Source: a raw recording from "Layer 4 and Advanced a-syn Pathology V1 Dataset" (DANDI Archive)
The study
Alpha-synuclein preformed fibrils, which seed Lewy-like aggregates, were injected into mouse primary visual cortex (V1), and neuronal calcium was imaged there in vivo. One set covers layer 4 (Scnn1a-Cre:GCaMP8s mice, 3-6 months after injection), the other advanced pathology (Thy1-jRGECO1a mice, 11-13 months).

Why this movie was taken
It is one of many runs collected to follow activity in V1. It shows live Thy1-jRGECO1a mouse 1161, 12 months after injection, in a spontaneous activity run; no stimulus is stated. The file does not say whether this mouse got fibrils or was a control. jRGECO1a is a red calcium indicator in excitatory neurons; it brightens when they fire and does not label aggregates. Left: two-photon fluorescence, fixed contrast. Right: dF/F in the same field against each pixel's 30th percentile in the clip, black 0% to white +44%; fine speckle is noise, embossed edges are tissue motion. The clip is 59.6 s, 150 frames 0.4 s apart, each averaging 4 raw frames (1677-2276 of 3000, 10 Hz), rigidly aligned and smoothed in time and space, so brief events are blunted. No bleaching correction. Depth and scale not recorded.

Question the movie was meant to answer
What spontaneous calcium activity, if any, occurs in this V1 field, where and when?

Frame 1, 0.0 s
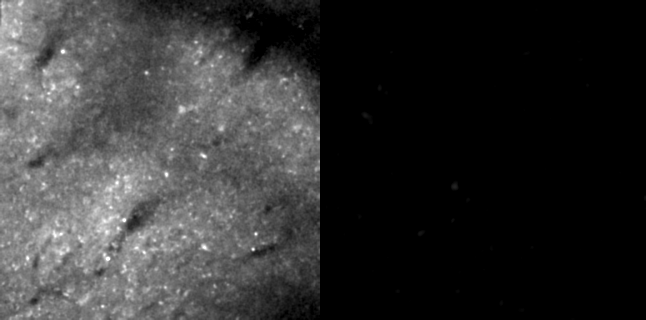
The tissue is the visual cortex of an ageing mouse, where excitatory neurons exchange signals through a dense felt of dendrites, axons and synapses. When a neuron fires, voltage-gated channels admit calcium, jRGECO1a binds it and brightens, and the signal then fades; in Thy1-jRGECO1a mice it halves within about 110 to 180 ms after visual responses [PMC6181368]. With no stimulus stated, any activity should come from ongoing cortical drive, which in other mice includes both sparse single-cell firing and shared input that lifts the neuropil over hundreds of micrometres [PMC5519560]. Alpha-synuclein aggregates could disturb either, but this animal's treatment is unknown and the indicator does not show aggregates.

At this moment the network is in a low phase: the dF/F panel shows nothing below each point's reference level, and most of the field lies about 6% under it, with only a few faint, isolated spots that may be weakly active cells or noise. The resting fluorescence is mostly granular neuropil, with few clearly outlined cell bodies. The steady bright puncta are probably indicator stored in lysosomes, which is known in these mouse lines [PMC6181368], or age-related lipofuscin; neither should follow firing. Unlabelled elongated gaps are probably blood vessels, and the dark corner is probably shadowed by a larger surface vessel.

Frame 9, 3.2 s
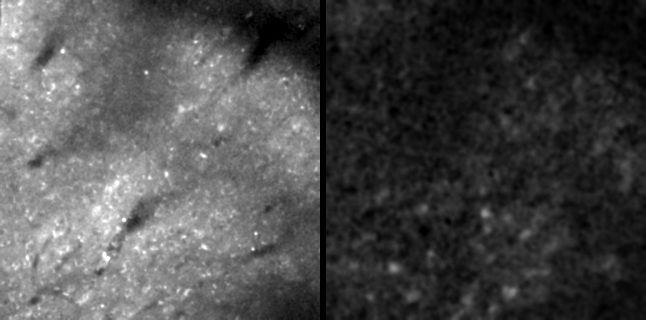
The excitatory network passes through two brief bouts of shared activity. From a low point at 0.4 s, jRGECO1a signal climbs about 15% across most of the neuropil to 1.6 s, falls back to a second low at 2.4 s, then rises again by 2.8 s and further at 3.2 s. This would suit bursts of common synaptic input loading many fine dendrites and axons with calcium, which then clears.

The first bout is strongest in a patch beside the shadowed corner, where one compact site is already rising at 0.8 s, ahead of the field, and fades through 2.0 s as a decaying calcium signal would. The second bout favours different tissue: compact spots in the lower half brighten at 2.8 to 3.2 s, so these are good candidates for firing cell bodies or dendrites.

Tissue movement is a poor explanation for the even part of the rise. The bright puncta and vessel outlines keep their position and sharpness while the neuropil between them brightens; the gaps look shallower only because light from the surrounding neuropil has increased.

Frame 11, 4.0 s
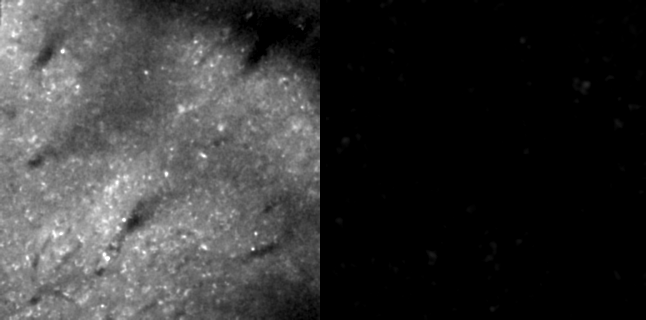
The shared activity dies away as common input wanes and cells clear their calcium. Between 3.2 and 3.6 s the compact spots in the lower half mostly dim while the neuropil's jRGECO1a signal eases, and by 4.0 s it has dropped about 10% from its peak, below the level at which dF/F becomes visible. The blackout is therefore a floor in the display: the underlying fluorescence falls over about 0.8 s rather than vanishing in one step. That is no faster than the indicator allows, since it halves within about 110 to 180 ms in Thy1-jRGECO1a mice [PMC6181368], so the pace is probably set by the fading of the input.

Puncta and vessel edges hold their sharpness through the fall, which argues against a focal shift.

A few sites outlast it, including a small cluster below the shadowed corner and spots in the lower half, all already faintly visible at 3.6 s. They are weak, but may be cells or dendrites whose calcium is still above their own reference.

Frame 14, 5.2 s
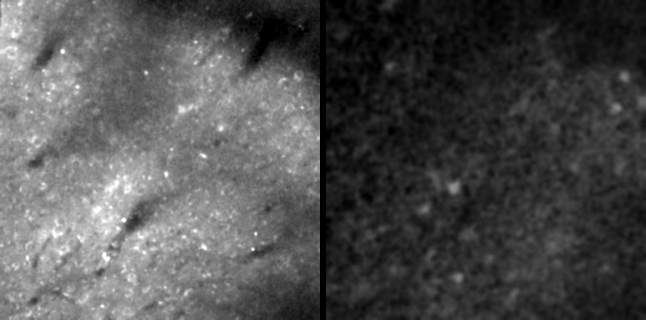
The network reaches the bottom of its quiet phase and then the neuropil rises again, as a graded build-up. The sites that outlasted the fall are gone by 4.4 s, as expected if they were decaying calcium, and the field is then at its lowest. jRGECO1a signal returns faintly at 4.8 s in the lower and right-hand tissue, and by 5.2 s it covers most of the field, about 15% above the low point and still weakest toward the upper-left vessel. Shared synaptic input reaching some dendrites and axons before or more strongly than others would produce this pattern. The raw tissue brightens without its puncta or outlines moving, so a focal shift is unlikely to be the cause.

Compact sites show more local activity. One left of the central vessel and one at the tissue edge beneath the shadowed corner are visible at 4.8 s, and the latter strengthens by 5.2 s. Two more appear only at 5.2 s: the brightest, beside the central vessel, and a ring-shaped cell beneath the corner. They brighten in place without a matching dark flank, as firing cells would. These are mostly not the sites seen at 4.0 s.

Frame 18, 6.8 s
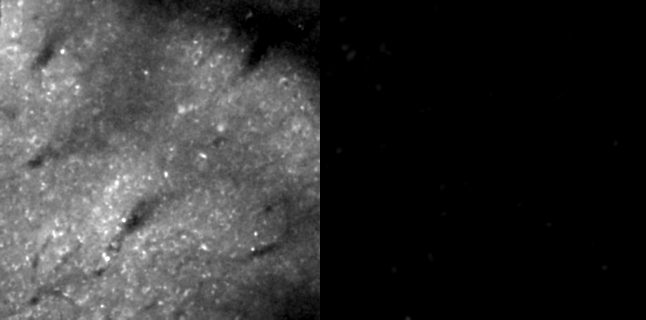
A few local sites, probably neurons or dendrites, take turns being active while the shared signal subsides. The neuropil holds its raised jRGECO1a signal at 5.6 s, then declines steadily through 6.0 and 6.4 s to below the visible level at 6.8 s, a fall of about 12% spread over 1.2 s. Against it, a pair of compact sites just beyond the central vessel's lower end brightens and stands out most at 5.6 to 6.0 s, fading by 6.4 s. Another, near the small vessel in the lower right, peaks at 6.0 s and keeps its signal to 6.4 s. The bright site beside the central vessel and the ring-shaped cell beneath the shadowed corner peak at 5.6 s and are much weaker by 6.0 s. Such staggered rises and decays over about a second suit separate bursts of spikes, each followed by calcium clearance.

The last step to 6.8 s continues the earlier decline while puncta and vessel outlines stay sharp. It probably reflects waning common input and calcium clearance, and the individual sites end at different times before it.

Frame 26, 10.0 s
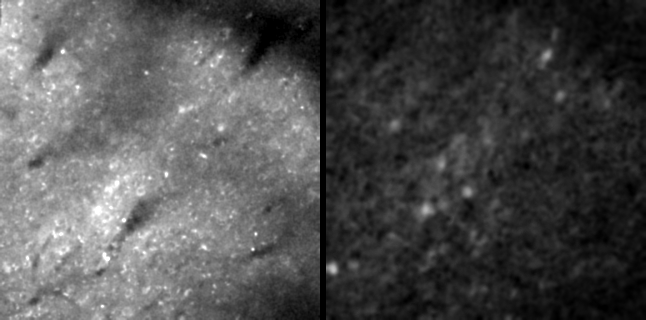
The shared input pauses and then several neurons or processes become active one after another on a slowly recovering background. jRGECO1a signal is at its lowest at 7.2 to 7.6 s, returns first on the side below the shadowed corner by 8.0 s, and covers the field faintly by 8.4 s.

Local events then follow separate timetables. A compact cell well below the corner stands out at 8.4 s and fades after 8.8 s. A site left of the central vessel's lower end brightens at 8.4 s, peaks near 8.8 s and is almost gone by 9.6 s. Of two neighbours below the corner, the one active first peaks at 9.6 s and halves by 10.0 s as the other strengthens. A site left of the central vessel, perhaps a cell body, holds its signal. By 10.0 s diffuse neuropil beyond the vessel's upper end rises, suggesting locally shared input, and three more compact sites come up: one beside that end of the vessel, one at the left field edge and one below the upper-left vessel.

This turnover, with neighbours moving in opposite directions while puncta stay put, is the pattern of separate cells firing in sequence.

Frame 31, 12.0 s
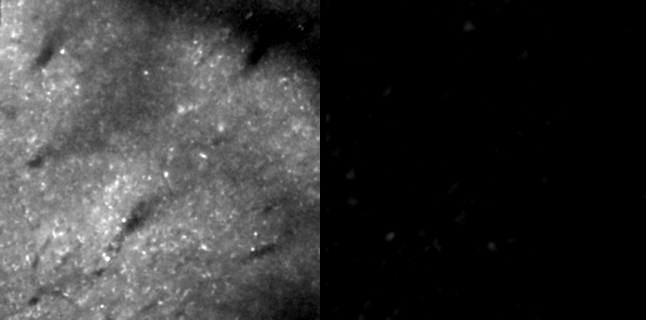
A neuron at the upper end of the central vessel has almost certainly fired, giving the clearest single-cell event so far. Its jRGECO1a signal begins to rise by 10.0 s, stands more than 30% above its surroundings at 10.4 and 10.8 s, halves by 11.2 s and is gone by 11.6 s. In the raw image it becomes a small bright ring, as expected for a cell body whose indicator is kept out of the nucleus by its export signal [PMC6181368]. The ring brightens in place while nearby tissue barely changes. The plateau probably reflects a short burst of spikes, then calcium clearance.

Some neighbours share the episode: the neuropil beyond that end of the vessel, a compact site below the upper-left vessel and another at the left field edge also peak near 10.4 s, as does the field as a whole, suggesting common input. Another site left of the vessel, bright at 10.0 s, has largely faded by then, so activity is not uniform.

The shared signal then declines in steps from 10.4 s through 11.6 s to below the visible level at 12.0 s. A fall spread over 1.6 s, with puncta and outlines unchanged, suits waning input and calcium clearance.

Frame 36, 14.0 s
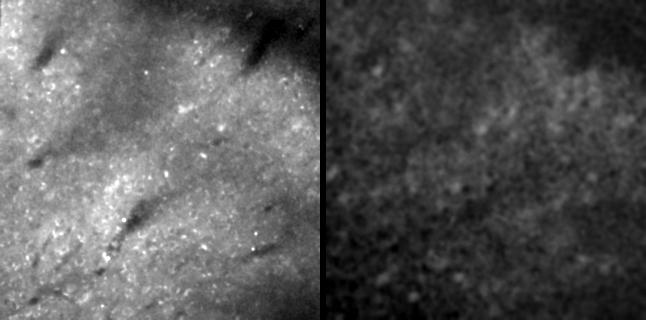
The excitatory network stays in a low phase for about a second and then recovers steeply. The neuropil's jRGECO1a signal lies about 9% below reference at 12.4 and 12.8 s, and no cell shows a transient large enough to survive the averaging. A few faint specks appear at 13.2 s, mostly in the tissue below the shadowed corner. Weak neuropil signal follows at 13.6 s and brightens strongly by 14.0 s, about 20% above the low point, still favouring the upper tissue and the corner side while the lower left lags.

The recovery after 7.2 s began on the same side, which would suit shared synaptic input repeatedly reaching dendrites and axons there first or more strongly. Puncta stay sharp and in place throughout, and the lower-right vessel gap narrows only because light from the surrounding neuropil increases, so a tilt or focal shift is a weaker explanation.

As the field rises, compact sites midway between the corner and the central vessel stand out at 14.0 s, and a site near the upper-left vessel comes up too. They are candidates for firing cells.

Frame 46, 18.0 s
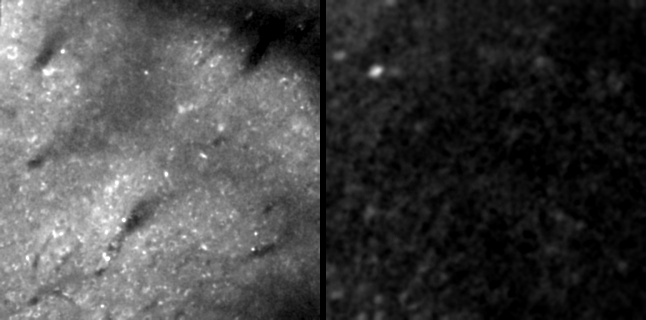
Individual neurons almost certainly fire in sequence here, within the strongest bout of shared activity so far, which peaks at 14.4 s and stays raised, with ripples, to 17.2 s. A ring-shaped cell beneath the shadowed corner brightens at 14.4 s. A ring-shaped cell body at the field edge, near the upper-left vessel, is brightest at 15.2 to 15.6 s. By 16.0 s several compact sites in the lower half light up with diffuse neuropil beyond the central vessel, suggesting shared input. Most fade by 16.8 s, when a cell in the lower tissue reaches about 40% above its surroundings and the ring-shaped cell beneath the corner is bright again; the cell left of the central vessel peaks with them. All three are largely gone by 18.0 s, so repeated spiking probably sustained their calcium.

The neuropil itself is not uniform: at 16.4 s the lower-right tissue is high while the upper left has dropped, and at 18.0 s the reverse holds, so different parts of the field receive input at different times.

By 18.0 s the shared signal has eased but not vanished, and a cell near the upper-left vessel brightens strongly in both images. It was also faintly raised at 14.0 s, and a common brightness change would not pick out one cell, so firing is the better explanation.

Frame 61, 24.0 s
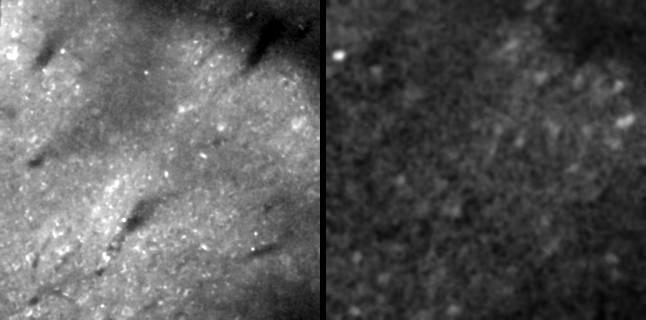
Individual neurons fire at separate times here, and one at the field edge fires again. The cell near the upper-left vessel has lost its jRGECO1a signal by 19.2 s, consistent with a brief burst and calcium clearance. A site farther below that vessel lights up at 20.0 s and holds almost 40% above its surroundings at 20.4 and 20.8 s, while the tissue under the shadowed corner drops to baseline. It then decays stepwise to nothing by 22.0 s. Two weaker sites midway to the corner also outlast that drop. Opposite trends like these favour local spiking over a common brightness change.

The shared signal rises twice more: a short bout peaks across the whole field at 22.4 s and has faded by 23.2 s, and a second begins mainly under the corner at 23.2 s and spreads by 24.0 s. Several probable cells there brighten together in the second, suggesting shared input; one well below the corner, active at 8.4 s, leads at 23.2 s. The ring-shaped edge cell, active at 15.2 s, is faint at 23.2 s and strong by 24.0 s in both images, so it has almost certainly fired.

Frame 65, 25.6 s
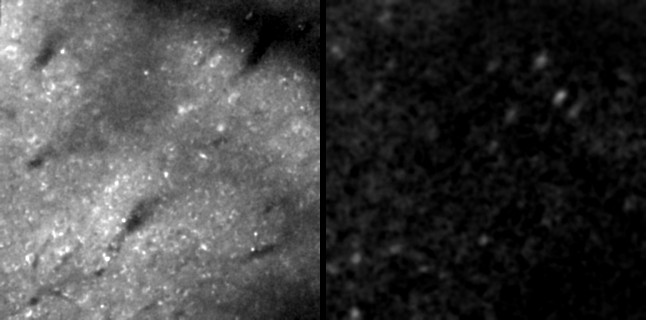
Neurons fire in relay while the shared neuropil signal fades. The ring-shaped edge cell holds its jRGECO1a signal to 24.4 s and declines gradually over the next second, while the pair of sites under the shadowed corner is mostly gone by 24.4 s. A cell near the field edge in the lower left, weak at 24.0 s, jumps at 24.4 s in both images, peaks at 24.8 s and has fallen by more than half by 25.6 s. That fast rise and slower fall almost certainly reflect a burst of spikes followed by calcium clearance. A probable cell above the small lower-right vessel follows a similar course.

The background peaks at 24.4 s and falls over about 1.2 s as common input wanes and calcium is cleared.

Two sites below the corner strengthen against that fall, at 25.2 to 25.6 s. The stronger is the neighbour that fired at 9.6 s, and it rises to about 20% above its surroundings while the raw image keeps its sharpness, so it has probably fired again.

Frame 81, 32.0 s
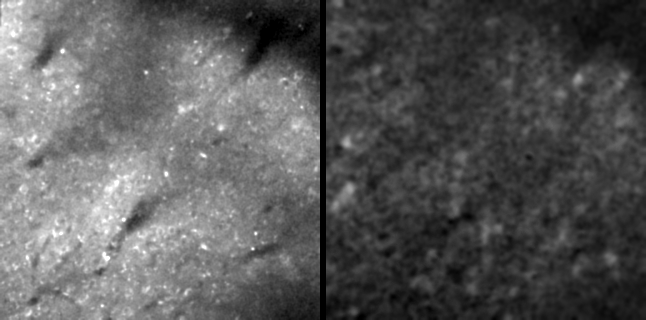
The network settles into a long, mostly quiet spell, broken by isolated firing and one weak shared bout, before a widespread rise. The sites under the shadowed corner are gone by 26.8 s, when a compact site between the central vessel and the right field edge stands out above weak neuropil; it is a candidate cell or dendrite. At 27.6 s the shared signal has dropped well below reference, yet one probable cell body just below the upper-left vessel is bright in both images. It has almost certainly fired, since a common brightness change would not lift it alone; it is not the cell active at 18.0 s, which lies closer to that vessel. Its signal is gone by 28.8 s, as expected after a brief burst.

A weak field-wide bout follows at 29.2 to 29.6 s, with a cell beside the upper end of the upper-left vessel bright at 29.6 s. It fades through 30.0 s, last in the left and lower tissue, and is gone by 30.8 s. By 32.0 s most neuropil has brightened by about 15% from that low, with compact sites under the corner and at the left edge. Shared input would do this; a slight loss of image match at 32.0 s means small displacements could affect individual sites.

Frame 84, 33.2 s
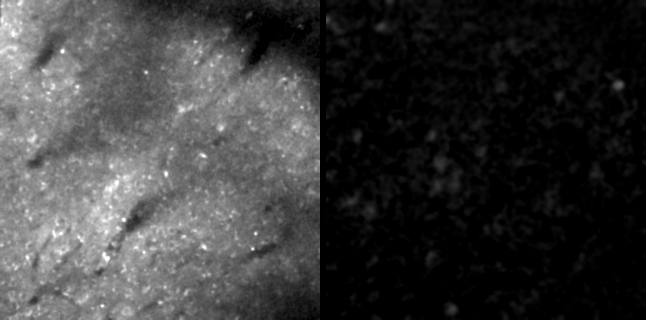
A few neurons stay active after the shared signal fades. The neuropil's jRGECO1a signal peaks at 32.4 s, eases by 32.8 s and is near its reference level by 33.2 s, a fall of about 13% over 0.8 s. Waning common input followed by calcium clearance can account for this pace.

The best candidate for firing is a site under the shadowed corner, at the ring-shaped cells there: it strengthens from 32.4 to 32.8 s while the background falls, then outlasts the fall. A site near the lower field edge emerges at 32.8 s and persists too. A cluster just beyond the central vessel's upper end, clearest at 32.4 to 32.8 s, leaves a faint remnant, perhaps local dendrites sharing input.

The two left-edge sites weaken from 32.0 to 32.4 s as the background still rises, suggesting separate calcium decay. The upper one gives way to an immediate neighbour, however, and the image match is slightly reduced here, so displacement could contribute.

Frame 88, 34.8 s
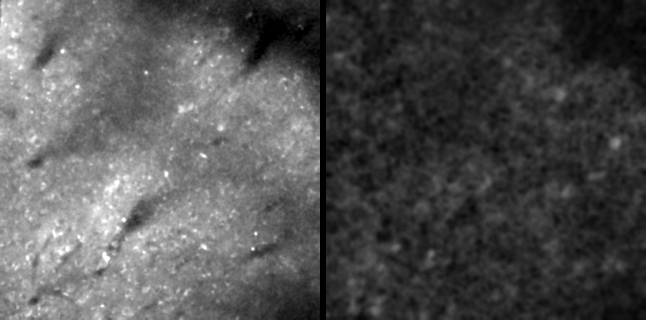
The network passes through a short low phase, then its jRGECO1a signal returns as a few probable cells become active at different moments. By 33.6 s the sites that outlasted the fall, including the one at the ring-shaped cells, are gone or down to a trace, as expected while calcium is cleared, and the shared signal reaches its low.

The neuropil then recovers steadily through 34.0 s, when only faint specks show, to 34.4 and 34.8 s, about 13% above the low. Within this rise, a compact site between the central vessel and the right field edge appears at 34.4 s and already weakens by 34.8 s, while a neighbour closer to that edge strengthens. A third, under the shadowed corner and faintly raised at 33.2 s, brightens only at 34.8 s; it was last bright at 25.6 s. These opposing time courses suggest separate calcium transients in cell bodies or dendrites, riding on common input.

Puncta and outlines stay sharp and in place, so the even rise is most likely the neuropil's own calcium.

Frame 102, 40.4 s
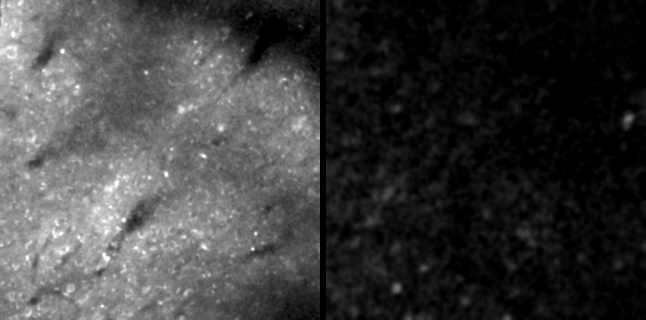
Individual neurons keep firing at staggered times while the shared jRGECO1a signal rises and falls twice. At 35.6 s the neuropil is high, mainly around the central vessel, with compact sites beside and below it that are mostly gone by 36.8 s and a ring-shaped cell beneath the shadowed corner that peaks at 36.0 s. A site well below the upper-left vessel, the one that fired at 20.4 s, strengthens to 36.4 s as the field falls, then weakens by 37.2 s, just when a different site between the central vessel and the right edge lights up. These opposing courses favour local spiking and calcium clearance. The field does not reach baseline between the two bouts: it stays a few per cent above reference at 36.8 s, as if input merely slackened.

The second field-wide rise peaks at 38.4 s, most strongly toward the upper-left vessel. At 38.8 s three compact sites midway between that vessel and the corner light up briefly. After the fall, a probable cell under the corner is bright from 39.6 s, strongest at 40.0 s and still raised at 40.4 s, so repeated spikes probably sustain its calcium. By 40.4 s a small ring-shaped cell near the lower-left vessel has also brightened, almost certainly by firing, against an otherwise quiet network.

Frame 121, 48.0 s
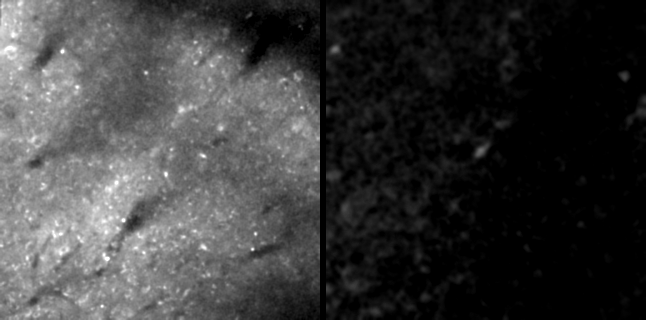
Single neurons keep taking turns on top of three field-wide swings that the neuropil itself probably produces. The shared jRGECO1a signal is lowest at 41.6 and 44.4 s and high at 42.4 to 43.6 s and 45.6 to 46.8 s, each change spread over about a second while puncta keep their sharpness. The cell under the shadowed corner has lost its signal relative to its own surroundings by 40.8 s and regains it at 42.4 to 43.2 s, so it has almost certainly fired again. A lower-left edge cell, active at 24.8 s, is raised at 42.0 to 42.4 s.

At 45.6 to 46.0 s a cluster near the lower-left vessel stands out, led by a cell almost 40% above its surroundings that also fired at 16.0 s, together with a site between the central vessel and right edge. Both fade to traces by 46.8 s, as a site below the upper-left vessel, at the position active at 18.0 s, and one under the corner emerge. This turnover suits brief local spiking and calcium clearance.

By 48.0 s those too have faded. A site just above the earlier ring-shaped edge cell, probably its neighbour, and a ring-shaped cell beneath the corner are raised, so both have probably fired. An elongated site beyond the central vessel's upper end may be another cell or a dendrite. Neuropil signal is left only on that side of the field.

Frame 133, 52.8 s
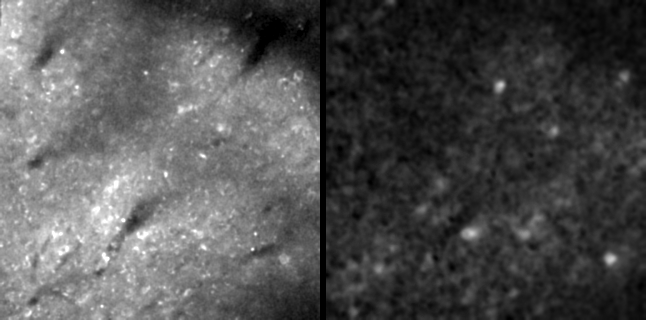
Neurons fire in two separate shared bouts, with a sharp low phase between them. The edge site and elongated site active at 48.0 s are down to traces by 48.8 s, in line with calcium clearance. Slight displacement of the tissue from 48.4 to 49.6 s makes the faint sites then less certain. At 50.4 to 50.8 s the neuropil rises across the field, and a cell near the upper-left vessel, at the position active at 18.0 s, and one near the small lower-right vessel brighten with it. The shared signal then falls about 15% in 0.8 s, to a low at 51.6 s.

The clearest event of the second bout is a cell just below the small lower-right vessel: its jRGECO1a signal emerges at 52.0 s, while the field is still low, then becomes strong at 52.4 to 52.8 s as a ring-shaped body appears in the raw tissue. That head start makes spiking almost certain. A site well below the shadowed corner, already active at 8.4 and 23.2 s, follows a similar course.

Other sites, beside the central vessel's lower end, farther right, and midway between the upper-left vessel and corner, come up at 52.4 to 52.8 s, with the ring cell beneath the corner, so common input probably recruits them together. The neuropil leads on the right at 52.0 s, opposite to its pattern at 48.0 s; puncta do not shift with it, so this probably reflects where input arrives.

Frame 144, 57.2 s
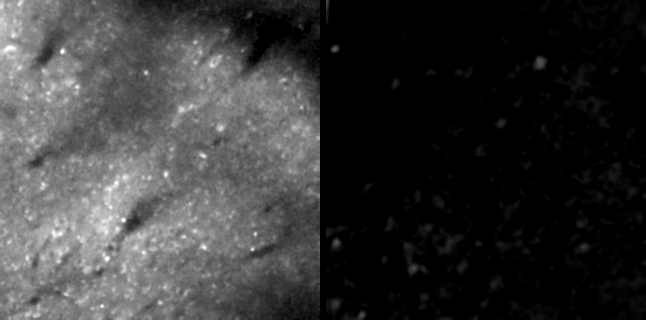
A few neurons keep firing in turn during a sustained raised phase of the network, then a movement disturbs the field. The neuropil's jRGECO1a signal stays about 5 to 8% above reference from 53.2 to 56.4 s, longer than the earlier bouts. The cell below the small lower-right vessel loses its ring and falls to a trace by 53.6 s, as calcium clearance after a burst would predict. At 54.4 s other sites rise briefly, including one just beyond the central vessel's upper end and one between that vessel and the right edge. The site midway between the upper-left vessel and the corner dims by 53.6 s, is lost at 54.4 s, then returns strongly at 55.2 to 55.6 s while its surroundings barely change, so it has probably fired twice.

At 56.4 s a site beside the ring-shaped edge cell, a ring-shaped cell beside the corner and an elongated site midway to the central vessel stand out, and all outlast the fall at 57.2 s. The cell beside the corner brightens as a crisp ring while fine detail elsewhere weakens, so firing is likely. The raw grain does soften from 56.0 to 57.6 s and rings beneath the corner disappear, so refocusing may help reveal the others. The softening starts while the field is still bright and outlasts the fall, which therefore probably has a neural part, as waning input.

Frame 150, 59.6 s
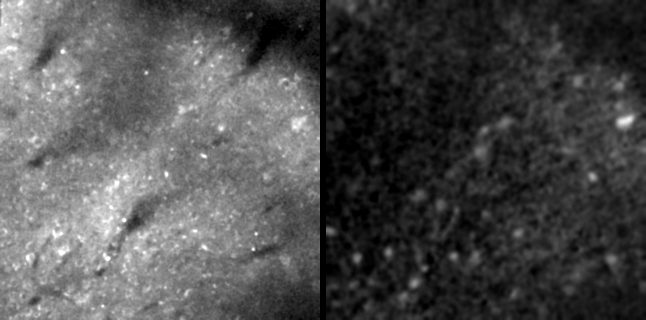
Individual neurons keep firing in turn to the end of the clip, and the last is among the most convincing. Below the shadowed corner, near the right field edge, a probable cell body emerges at 59.2 s and brightens strongly by 59.6 s in both images, far beyond the modest background rise. It lies where a site was bright at 24.0, 40.0 and 42.8 s, so the same cell has almost certainly fired again, although the clip ends before its calcium clears.

Earlier, sites near the central vessel's lower end strengthen from 58.4 to 58.8 s while the field dims, the brightest holding to 59.2 s, suggesting local spiking. To their right, one site fades after 58.8 s as a neighbour nearer the edge brightens. The elongated site beyond the vessel's upper end peaks at 58.0 to 58.4 s, then returns by 59.6 s with two neighbours, perhaps dendrites sharing input.

The three sites that outlasted the fall fade by 58.0 s, just as fine rings beneath the corner return. Calcium clearance is possible, but the tissue regains its focus at this moment and probably contributes. The field-wide rise from 57.2 to 58.0 s resembles the earlier ones and is probably mostly shared input.

